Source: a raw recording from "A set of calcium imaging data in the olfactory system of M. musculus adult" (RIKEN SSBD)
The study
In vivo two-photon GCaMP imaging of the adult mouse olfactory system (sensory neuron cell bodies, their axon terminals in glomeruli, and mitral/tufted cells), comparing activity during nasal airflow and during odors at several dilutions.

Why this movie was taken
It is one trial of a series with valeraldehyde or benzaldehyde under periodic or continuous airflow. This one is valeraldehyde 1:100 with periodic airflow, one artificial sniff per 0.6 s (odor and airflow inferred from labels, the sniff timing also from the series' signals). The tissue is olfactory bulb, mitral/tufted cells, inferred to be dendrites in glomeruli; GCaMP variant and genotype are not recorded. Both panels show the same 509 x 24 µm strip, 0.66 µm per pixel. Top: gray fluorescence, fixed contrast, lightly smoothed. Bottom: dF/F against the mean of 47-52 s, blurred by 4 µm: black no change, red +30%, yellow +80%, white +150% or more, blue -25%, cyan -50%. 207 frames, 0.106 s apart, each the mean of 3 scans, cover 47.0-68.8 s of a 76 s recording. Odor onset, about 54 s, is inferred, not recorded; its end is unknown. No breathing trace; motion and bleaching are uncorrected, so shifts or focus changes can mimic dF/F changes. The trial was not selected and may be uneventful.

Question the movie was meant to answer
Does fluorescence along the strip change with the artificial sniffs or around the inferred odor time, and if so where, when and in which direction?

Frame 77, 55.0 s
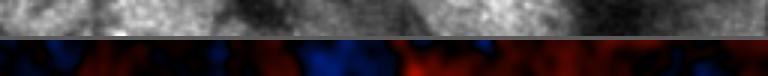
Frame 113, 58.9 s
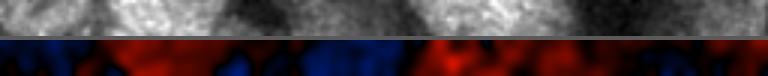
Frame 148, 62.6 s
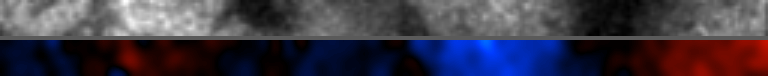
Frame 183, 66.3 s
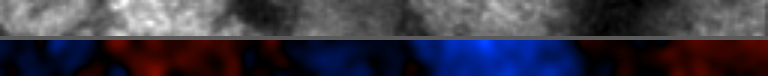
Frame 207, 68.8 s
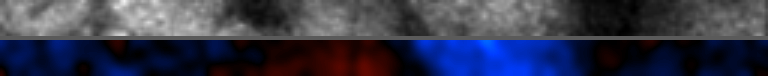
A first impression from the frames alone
The airflow rhythm survives suppression but changes phase. Seen over the full frame sequence, as recorded in the notes: before odor this glomerulus rose with the middle one. Afterwards it is lowest when the middle one peaks and eases about 0.2 s later, with about the pre-odor swing. The kymograph confirms that bands at the airflow period persist. Inference: early excitation may be lost or replaced by inhibition from earlier glomeruli, leaving a late input or rebound. Stray light from later glomeruli or airflow-paced motion could give a false phase.

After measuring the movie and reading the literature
Airflow rhythm's timing flips in a suppressed glomerulus
In two of two trials with one odor, a patch of mouse smell circuitry dims after the odor but keeps pulsing with each artificial sniff about a quarter of a second later than before, probably because a strong early pulse is lost and a weaker late one is laid bare.

The observation is real, for one glomerulus in 2 of 2 valeraldehyde trials with periodic airflow. The bright glomerulus right of the middle one is excited by the odor, then falls below baseline at about 60.4 s (127 to 91 units). Its sniff-paced rhythm keeps its size (7.9 and 7.8 units), but its peak moves from 27 to 264 ms after the middle glomerulus, in a 601 ms cycle; the second trial gives 21 to 259 ms. Continuous airflow gives the suppression without the rhythm. The two benzaldehyde trials do not show the flip here: this glomerulus, half as bright, is already late before odor.

The change is best read as a subtraction. The lost signal has nearly one phase across the glomerulus, close to that of the middle one. Before odor the rhythm is concentrated where fluorescence later drops (r 0.76-0.82 using independent frames); afterwards it follows remaining brightness and does not resemble the earlier map. A late part with weight 0.66-0.77 fits before odor, where noise alone would lower 1 to 0.69. With a more flexible early term the weight is 0.50-0.59 and the gain in fit is small, so a late part was probably there already, but its full size is not established.

The first reader's "lost early excitation leaving a late input" is therefore supported. "Inhibition from earlier glomeruli" is not shown: the suppression occurs when the middle glomerulus does not pulse and follows the glomerulus's own response. A late peak and an early dip are the same sine wave, so inhibition within the rhythm stays possible. Two other glomeruli change phase after benzaldehyde in the opposite direction, late to early, so no general rule about early signals follows.

Could processing have made it? Averaging three scans (0.106 s) and smoothing shrink and blur the swing but would act alike before and after odor. The strip is one plane, so light or structures from other depths, axial motion and blood signals remain possible. In-plane shifts are below 0.3 µm. Removing worst-case haze and common gain leaves the late rhythm over 210 ms behind the middle glomerulus, at less than half its size.

The nearest opened paper, PMC7378796, shows different sniff phases for tufted and mitral cells; PMC6597857 shows mixed timing within a glomerulus. A mixture losing its early members would fit, but cell identity and cause are untested. What is left as new is the post-odor reversal in one glomerulus; the probable source, Iwata et al. 2017, could not be read.

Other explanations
1. New sniff-locked inhibition beginning after odor (about 17%). For: E's trough falls within about 40 ms of D's peak. Against: a sizeable late part fits before odor. Inhibition paced by D is not needed for the suppression, which also occurs under continuous airflow with D not pulsing; its role in the rhythm is untested. Early inhibition present throughout is possible.
2. Stray or out-of-focus light from later glomeruli (about 13%). For: A, B, G and the dark gaps are late in the valeraldehyde trials, and the late weight (0.66, 0.77, 0.59, 0.46) roughly follows G's before/after swing ratio (0.75, 0.72, 0.67, 0.58). Against: gaps swing 1.0 and 2.2 units against 7.8 in E; the post-odor swing follows E's fine structure; subtracting the left-gap swing leaves 6.0 at +48 and 5.4 at +53 ms. Light from above or below E is not excluded.
3. Motion, blood-volume or gain artefact (about 9%). In-plane sniff-locked shift is at most 0.39 px (0.26 µm). In E the sideways part rose after odor (0.06 to 0.16 and 0.03 to 0.15 px) while the vertical part fell (0.26 to 0.04, 0.29 to 0.08); too small, by inference, for a same-sign swing across E. Removing A's fractional swing and the gap's swing leaves 3.6 at +9 and 2.8 at +19 ms, over 210 ms after uncorrected D but less than half the size.
4. Noise or display scaling (about 1%).

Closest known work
Nearest: PMC7378796 (opened): without odor, tufted and mitral cells lock to different sniff phases, also in GCaMP6f imaging; odor shifts phase in putative mitral cells and hyperpolarises putative tufted cells. Differs: single cells; passages read show no loss of one phase within a glomerulus after odor. Left as new: only the post-odor phase reversal with subtraction in one glomerulus.
PMC6597857 (opened): sister tufted cells of one glomerulus differ in inhalation-linked timing; clean air can suppress phasically. Differs: single inhalations, no before/after-odor comparison of phase in passages read.
PMC8059884 (opened): mitral/tufted suppression nearly always accompanies less glutamate input. Favours lost excitation; no phase reversal in passages read.
PMC3610170 (opened): sniff-driven glomerular imaging with apparent offset responses.
PMC13116878 (opened): glomerulus-specific basal activity partly driven by airflow; no sniff phase; cites Iwata 2017.
PMC5179112, PMC3432043, PMC4219419 (not opened, abstracts only): respiration gating and rhythm, functional transformations.

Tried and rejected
Gradual rotation of timing: not needed, the removed part has nearly one phase where E is bright. Shared-frame circularity of the map match: independent halves keep it at 0.76-0.82. Early term alone, without a late one: R2 0.84-0.88 against 0.89-0.91 with it, a modest gain. Lateral haze and common gain: subtraction does not undo the flip but reduces the swing. In-plane motion: small (after a check failed on a library argument). D-paced inhibition as cause of the tonic suppression: not needed. The gap between D and E was too narrow and slanted for a clean haze control.

